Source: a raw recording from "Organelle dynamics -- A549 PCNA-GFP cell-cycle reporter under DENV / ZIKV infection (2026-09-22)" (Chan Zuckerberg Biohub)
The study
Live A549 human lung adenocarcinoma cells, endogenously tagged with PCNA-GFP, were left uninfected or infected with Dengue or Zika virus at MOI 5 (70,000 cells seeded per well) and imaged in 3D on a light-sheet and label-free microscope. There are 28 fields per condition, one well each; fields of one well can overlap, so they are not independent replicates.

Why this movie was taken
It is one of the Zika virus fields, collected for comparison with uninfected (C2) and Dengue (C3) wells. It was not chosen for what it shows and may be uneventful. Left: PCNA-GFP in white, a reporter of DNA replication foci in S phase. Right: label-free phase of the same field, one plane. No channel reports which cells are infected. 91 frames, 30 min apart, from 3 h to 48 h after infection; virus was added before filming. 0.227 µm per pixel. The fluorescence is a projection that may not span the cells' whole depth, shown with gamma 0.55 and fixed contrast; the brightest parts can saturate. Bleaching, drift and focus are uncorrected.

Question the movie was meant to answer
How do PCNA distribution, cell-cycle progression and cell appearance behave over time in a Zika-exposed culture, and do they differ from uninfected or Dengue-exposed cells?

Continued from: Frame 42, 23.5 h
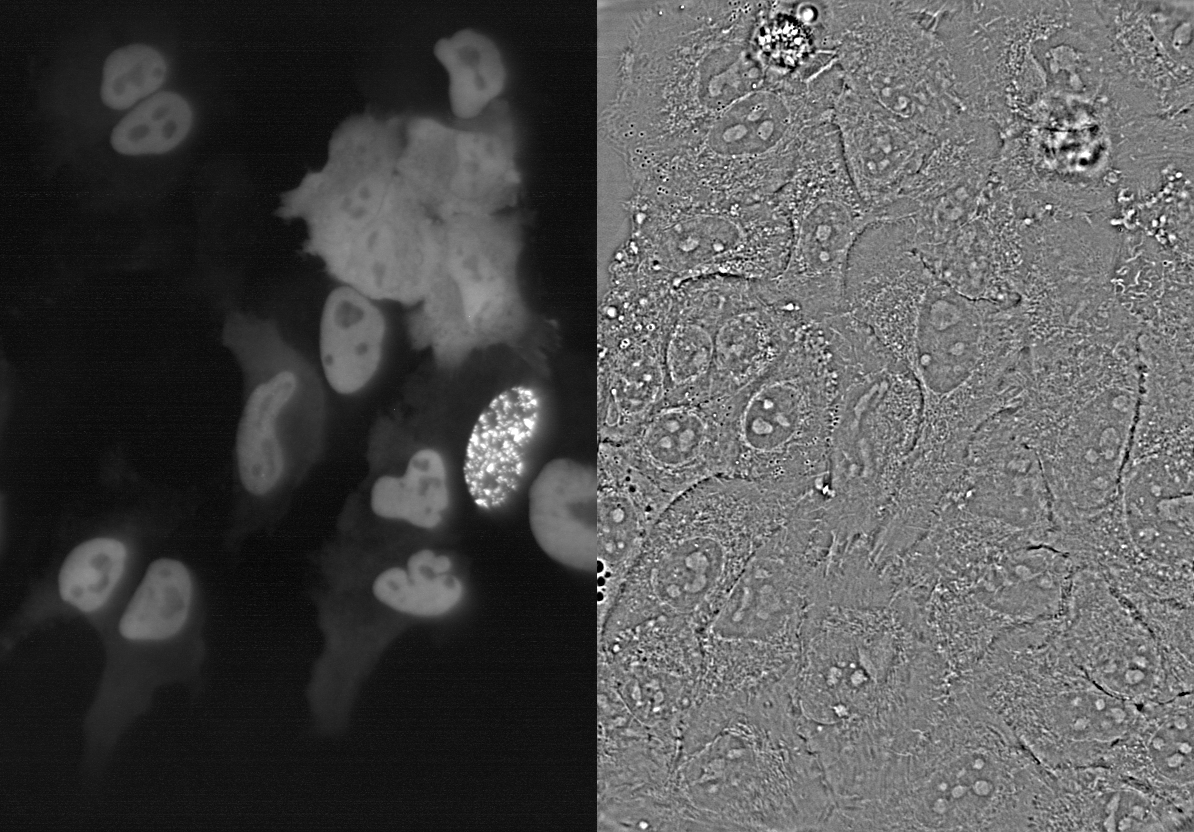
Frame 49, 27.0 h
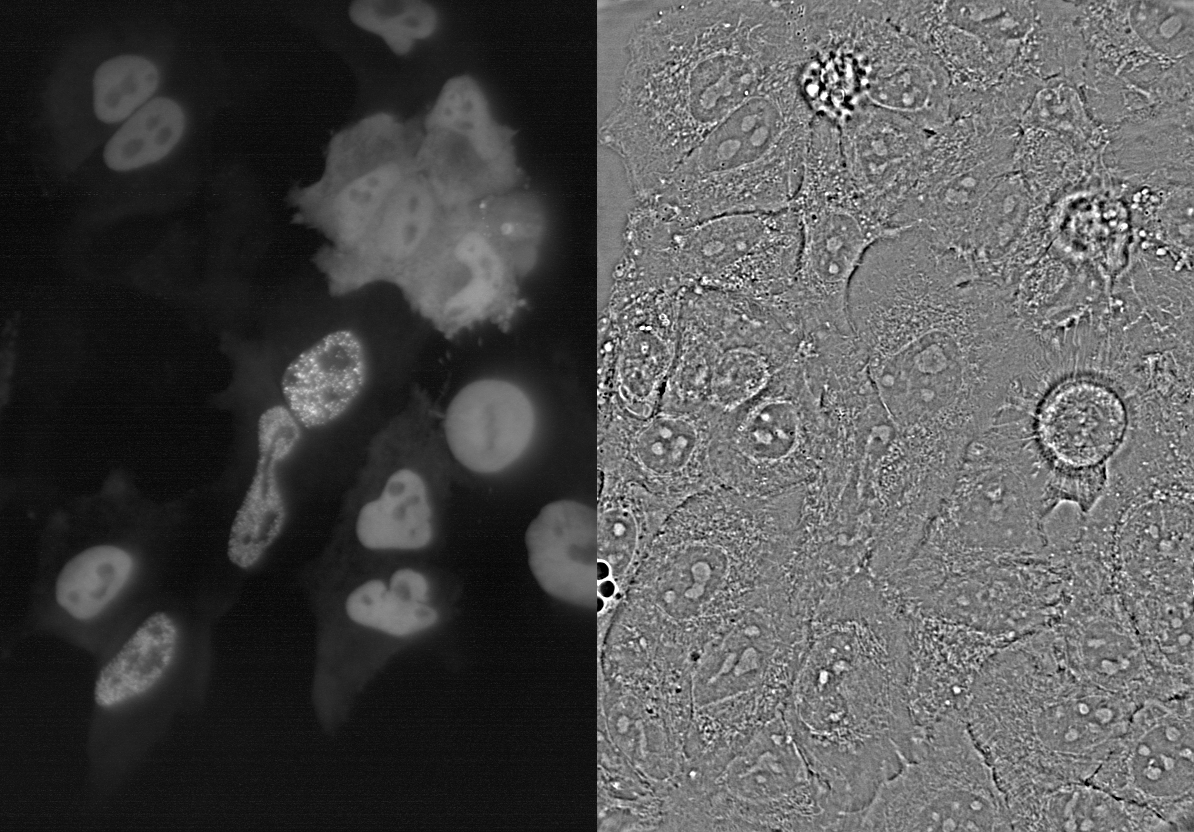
Late replication finishes in one cell while three others begin S phase, so exposure to Zika has not closed either gate of the cycle in these cells by 27 h. The elongated nucleus's foci merge into fewer, larger clusters by 24.5 h and are gone by 25 h, ending an S phase of about 13.5 h. Its nucleus is still intact at 26.5 h, but by 27 h the cell has rounded, with PCNA released and excluded from a metaphase plate. G2 thus lasted roughly 2 h.

The bent, furrowed nucleus gains fine foci by 24 h, only 5 h after its birth, and narrows to a thin waist, with replication in both ends, so this distortion does not prevent origin firing. Its sister, the other lower-left daughter, follows at 25.5 h, while the left-edge cell's daughter beside it stays diffuse. The central nucleus, unstaged until now, fills with foci between 26.5 and 27 h: it was in G1 or quiescent, apparently since filming began.

The bright cluster shows no foci. The two refractile bodies persist, and no new death is evident.

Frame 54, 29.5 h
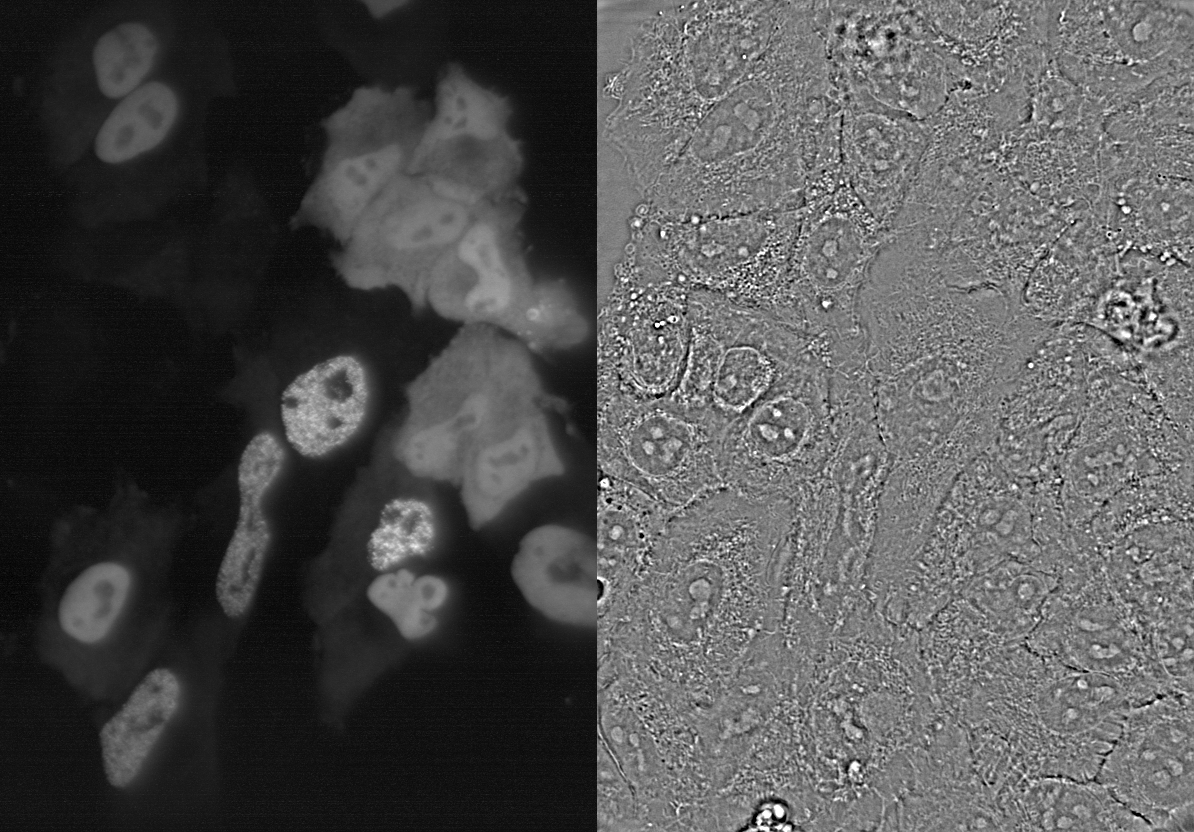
The last mitotic cell completes division while one daughter of the earlier lobed cell enters S phase, so both transitions remain active at 29.5 h after Zika exposure. The metaphase cell is two blebbing daughters by 27.5 h. They spread rapidly, losing most blebs by 28.5 h, and nuclei with nucleolar gaps emerge by 29.5 h, though PCNA remains substantial in their cytoplasm.

One lobed daughter nucleus fills with foci between 28.5 and 29 h, about 14.5 h after its birth; its sister stays diffuse. Shared ancestry therefore does not guarantee synchrony, although the lower-left sisters started within 1.5 h of each other. The central nucleus enlarges as its foci become denser. The furrowed nucleus keeps its foci, while its lower-left sister's have become finer and fainter.

A blebbing, refractile cell appears at the lower edge at 28.5 h, perhaps dying, although division or a drifting body is possible. The right-hand refractile body moves together with a PCNA-labelled bulge of the bright cluster, suggesting attachment or perhaps engulfment.

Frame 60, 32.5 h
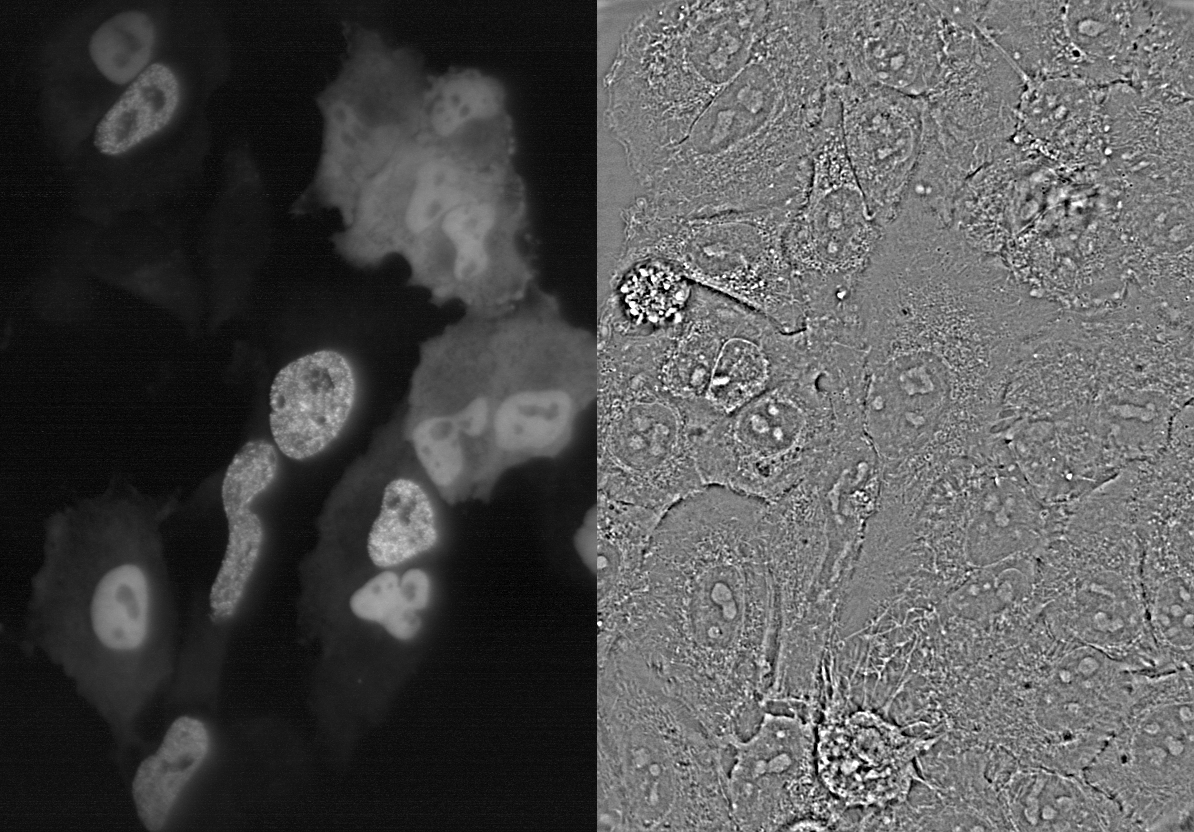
Another cell crosses from G1 into S while death probably spreads among its unlabelled neighbours. In the upper-left pair, one diffuse nucleus gains PCNA foci between 30 and 31 h, placing it in G1 until then; its partner stays diffuse. S-phase entry therefore remains open 31 h after Zika exposure.

Most cells already replicating continue. The central nucleus's foci spread into its nucleolar gaps about 6 h after starting, and the lobed daughter's nucleus enlarges as its coarse foci become finer and more even. The furrowed nucleus's sister is an exception: about 7 h after starting it is almost smooth, having lost its foci gradually without ever forming late-S clusters, so its replication has probably stalled or been cut short. The daughters born at 27.5 h spread further and their nuclei now stand out better from the cytoplasm, consistent with continuing PCNA import.

An unlabelled cell at the left collapses into a granular, refractile body by 32 h, probably apoptosis. Another, near the bottom, rounds up on retraction fibres with a rough surface; mitosis and death both remain possible. The right-hand refractile body moves over the bright cluster and stays there, strengthening the case for attachment but not proving engulfment.

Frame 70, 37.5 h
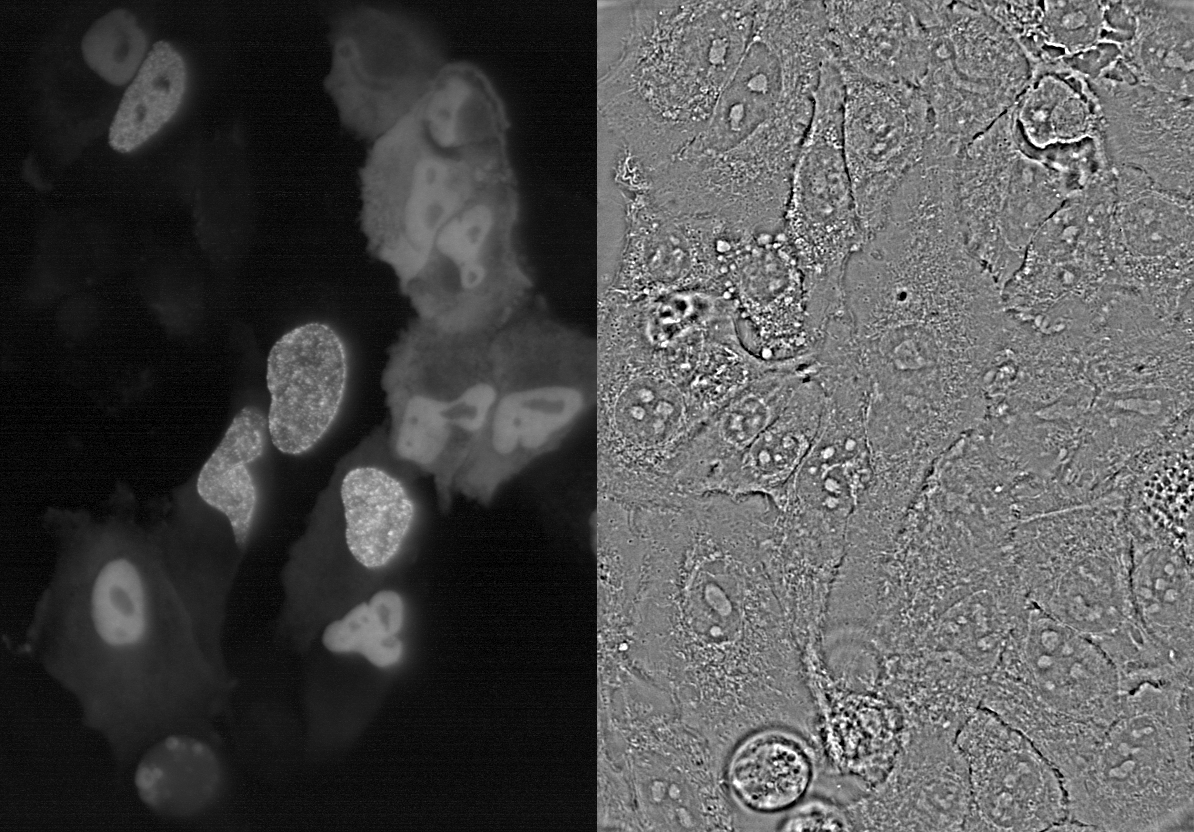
A cell whose replication had already faded now dies, while its neighbours go on copying DNA. The furrowed nucleus's sister, in S from 25.5 h, is smooth but intact at 34 h; at 34.5 h its nucleus is broken into several condensed PCNA-bright pieces amid violent blebbing, as in apoptosis. By 36 h it is a rounded body with weak PCNA, perhaps swollen. It follows the upper-right cell in fading and then dying, but its infection status is unknown and two cases cannot establish a cause.

The central nucleus's foci become finer and gain a peripheral rim, suggesting progression toward mid-S. The lobed daughter's foci fill its nucleolar gaps while its sister stays diffuse, and the furrowed nucleus shortens, still replicating after about 13 h. The upper-left nucleus's foci grow fainter without coarsening.

The rough cell near the bottom loses its fibres without dividing, so death is now likelier than mitosis. Two unlabelled cells at the left divide, one giving two blebbing daughters by 34 h, the other rounding at 35.5 h and splitting by 36 h. A cell in the bright cluster acquires a rounded, crescent-edged outline, perhaps from retraction or a cell-in-cell arrangement.

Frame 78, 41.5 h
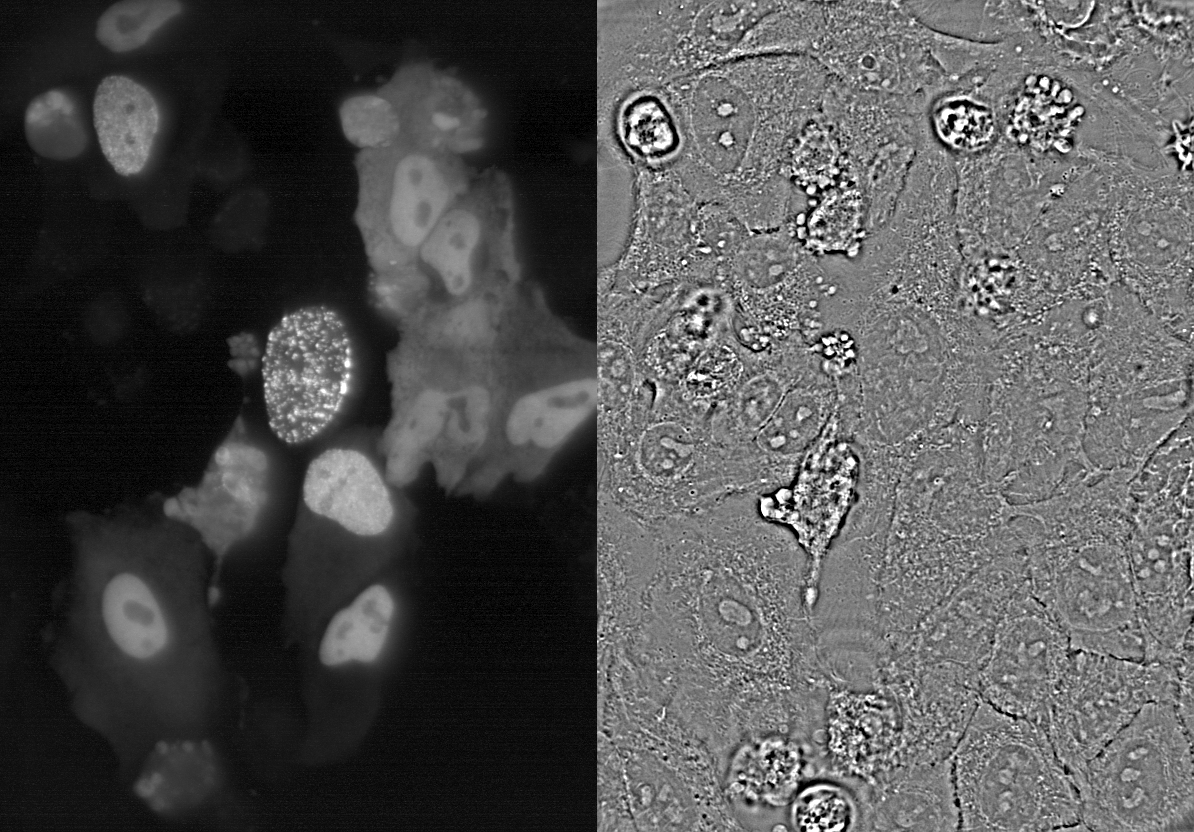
Cell death is now accelerating, though replication and division continue beside it. The furrowed cell still carries foci at 40 h, about 16 h into S phase, though they are fading without late-S clusters; by 41 h it is blebbing with its nuclear PCNA pattern lost, and then it retracts and leaves a labelled fragment. The diffuse cell of the upper-left pair blebs at 40 h and becomes a refractile body, while its replicating partner persists. In the upper bright cluster, one diffuse cell blebs by 38.5 h and rounds up, and the crescent-edged cell blebs by 41.5 h. Death outside S phase weakens any idea of S-specific vulnerability. Apoptosis fits, and the timing suits Zika cytopathy; uninfected fields filmed the same way show few such deaths, so light damage alone is a poor explanation.

The central nucleus's foci coarsen into bright clusters with a strong rim, so it is moving from mid to late S. The lobed daughter's foci instead disperse between 37.5 and 38.5 h, after only about 9 h and with no late-S clusters, leaving faint mottling. It may not have finished copying its genome, so calling it G2 is unsafe.

Unlabelled cells still divide: one at lower right splits by 39 h, one at the left is at metaphase at 39 h, and one at the upper left splits by 41 h.

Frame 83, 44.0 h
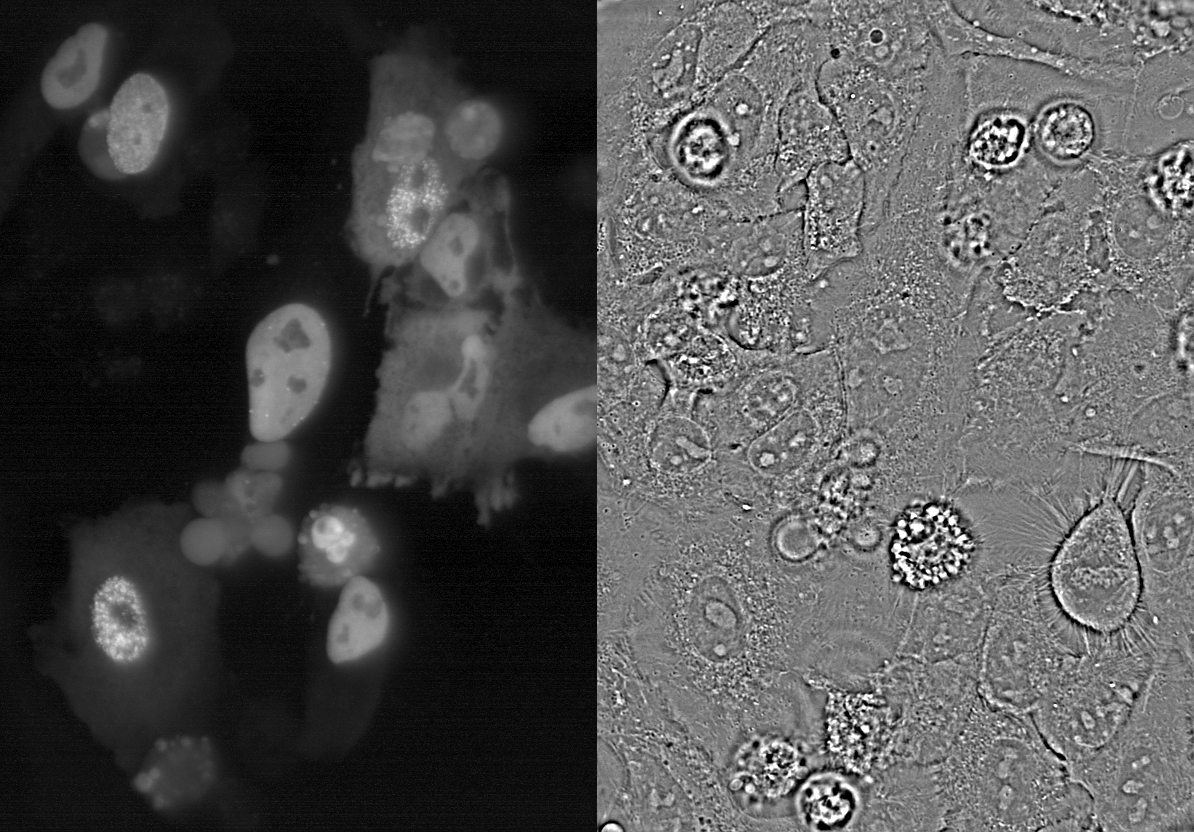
Replication gates keep opening and closing at 44 h after Zika exposure while apoptosis takes more labelled cells. The central nucleus finishes S phase: its foci merge into fewer, larger clusters by 43 h, nearly all disperse by 43.5 h and nucleolar gaps return, so it is probably in G2 after about 16.5 h of replication, just beyond the 12.5–16 h of uninfected cells. Two diffuse nuclei enter S. One, in the spread lower-left cell, starts by 43.5 h; it is the left-edge cell's daughter, so its G1 or quiescence lasted about 30 h. The other, a daughter in the upper bright cluster, starts by 44 h, about 25 h after birth.

The cell below the central one, the lobed daughter that lost its foci by 38.5 h, blebs explosively between 42.5 and 43 h. Its PCNA collapses into bright rounded bodies, probably a fragmenting nucleus. It is another cell to die after its foci vanished without a late-S stage. The furrowed cell's remains swell into large smooth blebs by 44 h, suggesting secondary necrosis.

At lower right, an unlabelled cell rounds up on retraction fibres with a probable metaphase plate.

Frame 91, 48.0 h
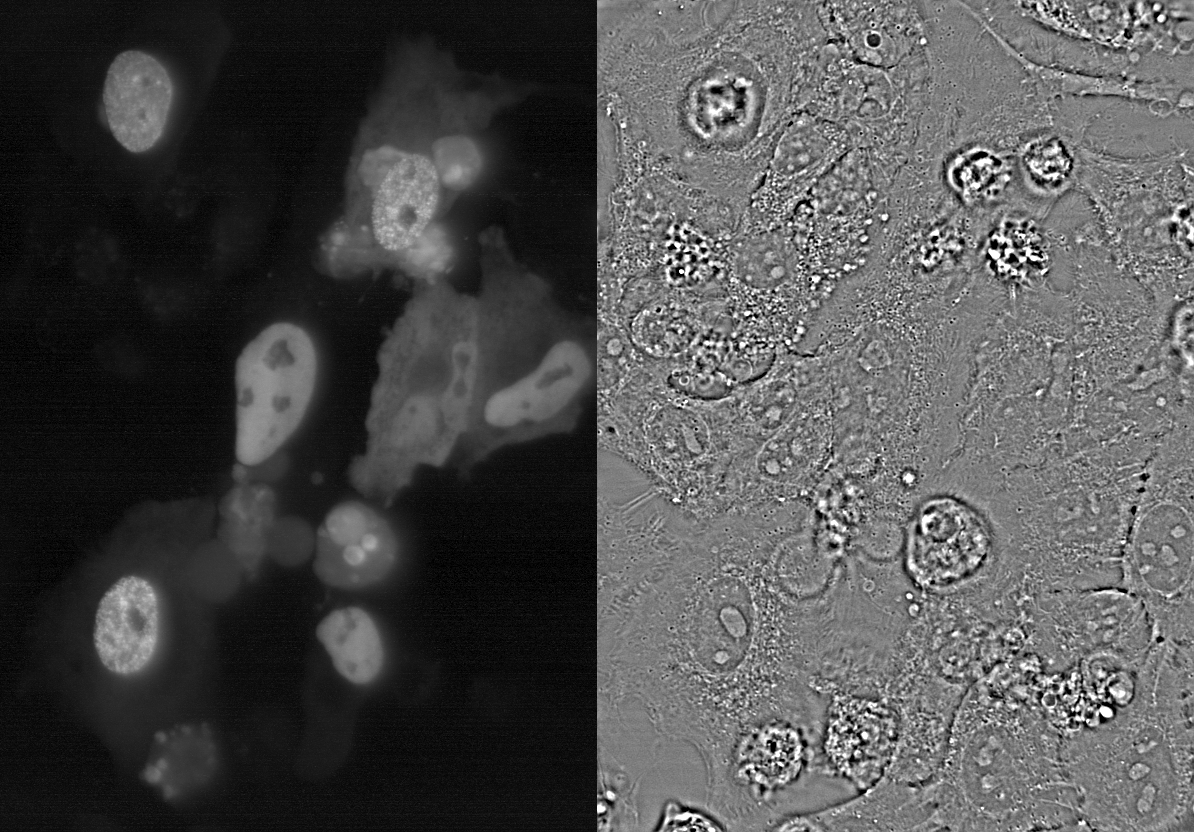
Death and genome duplication still run side by side at 48 h. The central nucleus sheds its last peripheral PCNA spots by about 46 h, finishing S phase, and has not divided by 48 h. That is about 4.5 h after most foci dispersed; one uninfected cell waited more than 10 h, so arrest cannot be inferred. The two newest S-phase nuclei keep replicating as their foci become finer and more even. The upper-left nucleus is only faintly mottled about 17 h after starting and has never formed late-S clusters, so its replication has probably stalled.

In the bright cluster, the diffuse cell pressed against the replicating one is intact at 46.5 h but a blebbing remnant by 47 h, probably apoptosis. The fragmented lobed daughter swells into a smooth sphere around condensed PCNA bodies, and the furrowed cell's blebs dim, suggesting secondary necrosis with leaking membranes.

The probable metaphase cell has evidently divided, since two flat cells with separate nuclei occupy its place by 45 h. Unlabelled cells nearby collapse by 44.5 and 46 h. Three uninfected fields hold few refractile bodies at this time, whereas a second Zika field and a Dengue field accumulate many, so the deaths fit late flavivirus cytopathy; attributing any one of them still requires an infection marker.

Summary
PCNA loads at replication forks, so its foci track each cell through S phase until late-replicating chromatin is copied and the clamps are released. From 3 to about 30 h the culture mainly cycled. Labelled cells divided at about 4.5, 13.5, 14.5, 18.5–19 and 27.5 h, about 1.5–3.5 h after their foci dispersed where both were seen. Daughters blebbed, respread and re-formed nuclei. New S phases began at about 4, 11.5, 12, 24–27, 29 and 31 h. Three that ran to completion lasted about 13, 13.5 and 16.5 h. Others lost their foci without the usual late clusters.

Isolated deaths appeared at 15 and 22 h, then became frequent after about 32 h. The dying cells blebbed, lost nuclear PCNA organisation and rounded or fragmented, as expected of apoptosis; some later swelled, suggesting secondary necrosis. Two nuclei still entered S at 43.5–44 h, about 30 and 25 h after their birth. At 48 h replicating cells stood beside remnants.

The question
The movie, set beside control fields, answers this partly. Cells entered S, finished it and divided, so exposure did not impose a uniform early arrest (for example 14.5 and 23.5 h). S phases of 13–13.5 h are normal here: fourteen in three uninfected fields lasted 12.5–16 h. No brightly labelled cell divided after 27.5 h, but dim or unlabelled ones did until about 44.5 h. Appearance worsened late: mostly spread cells at 23.5 h, scattered dying cells at 37.5 h and many refractile or swollen bodies at 48 h. A second Zika field and a Dengue field worsened similarly, while uninfected fields filmed the same way kept dividing with few deaths. That makes light damage alone unlikely and fits reports of A549 apoptosis 48 h after high-dose Zika infection (cited in PMC7349056). No marker shows infection, and each condition is one well, so this is a consistent difference, not proof.

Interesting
1. Several S phases faded instead of ending. All fourteen uninfected nuclei gathered PCNA into bright late clusters before release. Here the upper-right daughter (from 12 h), both lower-left sisters, one lobed daughter and the upper-left nucleus did not, and four of these five died. The central nucleus coarsened normally in the same frames, so focus is not the cause. At least two Dengue nuclei also faded, but three S phases followed in another Zika field completed. Low-dose hydroxyurea suppresses mid and late PCNA patterns in HeLa cells (PMC3447815), so replication stress is possible, as is early cell death. Confidence is moderate; combine EdU pulses, γH2AX and viral antigen staining.

2. G1 length varied widely. The lower-left sisters entered S within about 6.5 h of birth, one lobed daughter after 14.5 h, and its sister not within 33 h. Nuclear shape is a weak explanation, because lobed sisters in an uninfected field entered S about 0.5 h apart. Unequal p21 or unequal infection are possible; combine lineage tracking with p21 and antigen staining.

3. The bright cluster kept strong PCNA outside its nuclei for many hours after division. An uninfected sister pair did so for about 10 h, so impaired import by Zika is not needed; excess PCNA or overlying cytoplasm is likelier. The 3D stacks and an independent import reporter would decide.

